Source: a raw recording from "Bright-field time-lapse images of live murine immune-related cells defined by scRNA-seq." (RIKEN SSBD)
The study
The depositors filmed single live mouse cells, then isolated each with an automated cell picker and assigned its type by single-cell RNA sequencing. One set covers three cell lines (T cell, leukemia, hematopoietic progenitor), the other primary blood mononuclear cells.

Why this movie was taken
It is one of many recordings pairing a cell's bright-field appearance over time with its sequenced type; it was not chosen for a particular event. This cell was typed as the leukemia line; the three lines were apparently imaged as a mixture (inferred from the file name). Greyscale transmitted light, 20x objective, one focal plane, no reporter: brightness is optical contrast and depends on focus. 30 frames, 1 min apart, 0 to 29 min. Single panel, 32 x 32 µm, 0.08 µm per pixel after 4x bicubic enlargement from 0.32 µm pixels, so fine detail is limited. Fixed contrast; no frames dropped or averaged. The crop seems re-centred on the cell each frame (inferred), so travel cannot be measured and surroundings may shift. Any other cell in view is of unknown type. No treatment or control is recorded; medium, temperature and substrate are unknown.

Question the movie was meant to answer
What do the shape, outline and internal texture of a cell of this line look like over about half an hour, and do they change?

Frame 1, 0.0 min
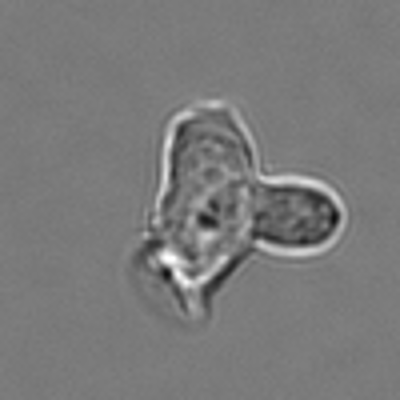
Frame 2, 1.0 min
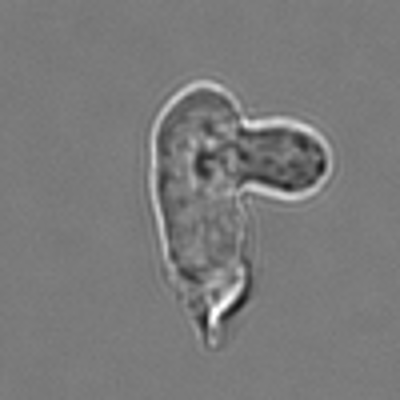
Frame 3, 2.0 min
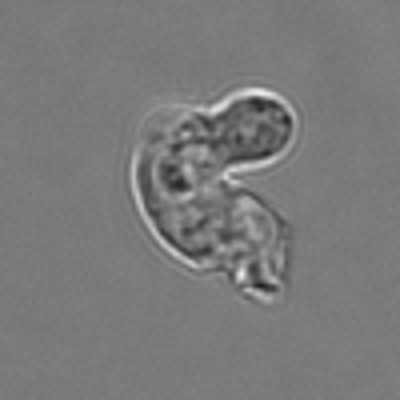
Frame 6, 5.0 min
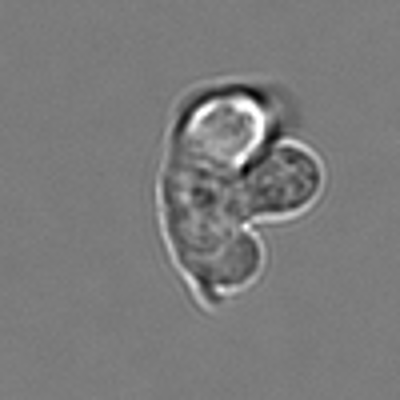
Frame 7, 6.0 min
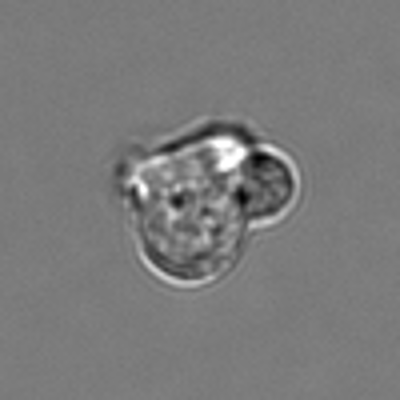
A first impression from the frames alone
The lobe keeps one size, optical contrast and focus for 29 min while the body reshapes and repeatedly rises out of focus. The lobe stays about 6 µm wide with a bright rim and, apart from the overlaps at 14, 18 and 19 min, a dark granular interior. The body's edge flips between bright-rimmed and dark-rimmed almost every minute. So two mechanical domains sit side by side: a stiff or steadily tensed rear at constant height, and a labile front. T-cell uropods are often lifted off the substrate, whereas here the body seems to rise and the lobe stays in the focal plane. Treated as spheres about 6 and 11 µm across, the lobe would hold only about one sixth of the body's volume. That is small for a cultured blood-line cell and favours a uropod or fragment over a whole second cell. The outline resembles the 'hand-mirror' shape described for some leukemic lymphoblasts (established knowledge; the link is inference).

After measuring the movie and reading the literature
A steady rear knob trails a crawling cell
In this one film a mouse leukemia cell crawls for half an hour with a rear knob about 6 micrometres wide that keeps its width and focus while the front reshapes and goes in and out of focus, which fits the ordinary rear pole of a migrating white blood cell, although no test of stiffness, height or attachment was possible.

Tests that would settle the mechanism, namely a nuclear label, uropod markers, z-stacks and stiffness, cannot be run on this film. What follows is one cell in one movie.

A migrating white blood cell usually has a busy front and a knob-like rear, the uropod. The first reader saw a rear knob that stays the same while the body changes, and proposed a stiff rear beside a labile front.

The description holds. The lobe's rim fits a circle 6.01 µm across, sd 0.23, in 30 of 30 frames, and stays sharp at 0.59 ± 0.04 µm; the same measure reads 1.01 µm on a blurred lobe elsewhere. The lobe edge is bright-rimmed on 83-100% of its length, the body edge on 27-80%. In 22 of 30 frames no body arc of equal length is as bright; in 8 some are. Contrast drifts, and only width is fixed, since the outline becomes rounder. Width constancy is not special: lobes in two other movies vary by only 5-8%.

The record of travel was thought lost because the crop is re-centred. The faint background texture restores it: consecutive crops register with peaks of 0.56-0.74 and near-zero closure error, a known shift is recovered, and unrelated movies give 0.26-0.51 with scattered shifts. The texture may belong to the camera or the dish; either gives the crop's path, apart from stage drift. The lobe travels about 143 µm at a median 4.1 µm/min and moves towards the body in 29 of 29 steps. It is a true rear end, and it is not anchored for the half hour, which overturns my first reading.

Late on, a faint thread leaves the lobe's free end at about 128°, opposite to the lobe's travel just before, and the lobe then slows. A retraction fibre is the natural inference; a free-angle search also picked unrelated directions, so the thread is supported, not proven.

Focus drift or cropping cannot make lobe and body differ within one frame, and enlargement treats both alike. Body material of opposite contrast crosses a still-sharp lobe in three frames, so heights differ; which is higher is inferred. Stiffness is untested. A towed small cell would also trail, and is not excluded.

The full pattern appears in 0 of 5 other movies; a persistent lobe in 2 of 5, with focus reversed in one. No claim about the line follows.

The nearest paper opened describes hand-mirror migrating T cells with a dynamic front and a uropod; leukemia lines crawl with uropods too. The record is silent and no paper was found. What remains new is a long label-free record of a known form.

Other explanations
1. Small second cell or fragment towed behind (about 12%): would also trail. Against: broad continuous neck in several frames, no nucleus-like structure, about one sixth of body volume as spheres. Not excluded without a nuclear label.
2. Rear anchored and front free throughout: rejected by travel.
3. Rear stiffer or more tensed than the front: compatible, untested; a rear that is simply not protruding looks the same.
4. Focus drift alone: rejected, lobe and body differ within single frames.
5. Cropping or enlargement: crop re-centres sometimes near the lobe (frames 4, 14-18, 22-27), which cannot produce width or polarity. Bicubic 4x enlargement smooths detail but acts on lobe and body alike.
6. Leukemia-specific hand-mirror form: not needed, the term is used for normal migrating T cells.

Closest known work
PMC2276041 (opened), nearest: migrating T cells are 'hand-mirror shaped', broad dynamic front and a small rear uropod that can transiently anchor them. Same layout. Differs: 3-D collagen, uropod 3-5 µm long and about 3 µm wide (text garbled), no focus or width time course.
PMC8058417 and PMC10651737, opened: lymphocytes can have rear attached and front detached, or the reverse with a raised uropod. Differ: human T cells, coated surfaces, flow; attachment not measured here.
PMC9763939 (opened): B-leukemia lines crawl with pronounced uropods; human, confined.
PMC7010256 (opened): CLL cells polarise with a uropod.
PMC4598863 (abstract only): more rigid rear and softer front in Dictyostelium.
PMC3808352, PMC9630475 (openings only): neutrophil uropod retraction defects.
Left as new: only the half-hour width, focus and path record of one unlabelled mouse leukemia cell.

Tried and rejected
Rear anchored throughout: my own earlier preferred reading, rejected by background registration. Automatic lobe length and neck width: unreliable, body enters the scan line. Free-angle thread search: gave other directions in several frames, with scores as strong as the thread's at frames 5 (174°, z -7.4) and 8 (216°, z -6.3), so it cannot stand alone. Fixed-direction test: direction chosen after seeing a check. Eight-frame window search over all directions returns 128-130° for windows starting at 17-23 and scores up to -1.5, against -0.3 to -0.6 elsewhere; but in frames 23-30 isolated directions with few usable frames reach -2.0. Whole-outline flips are not unique: 0.44-0.99 in plate14_43, 0.47-0.88 in plate9_46. High-gain view unusable.

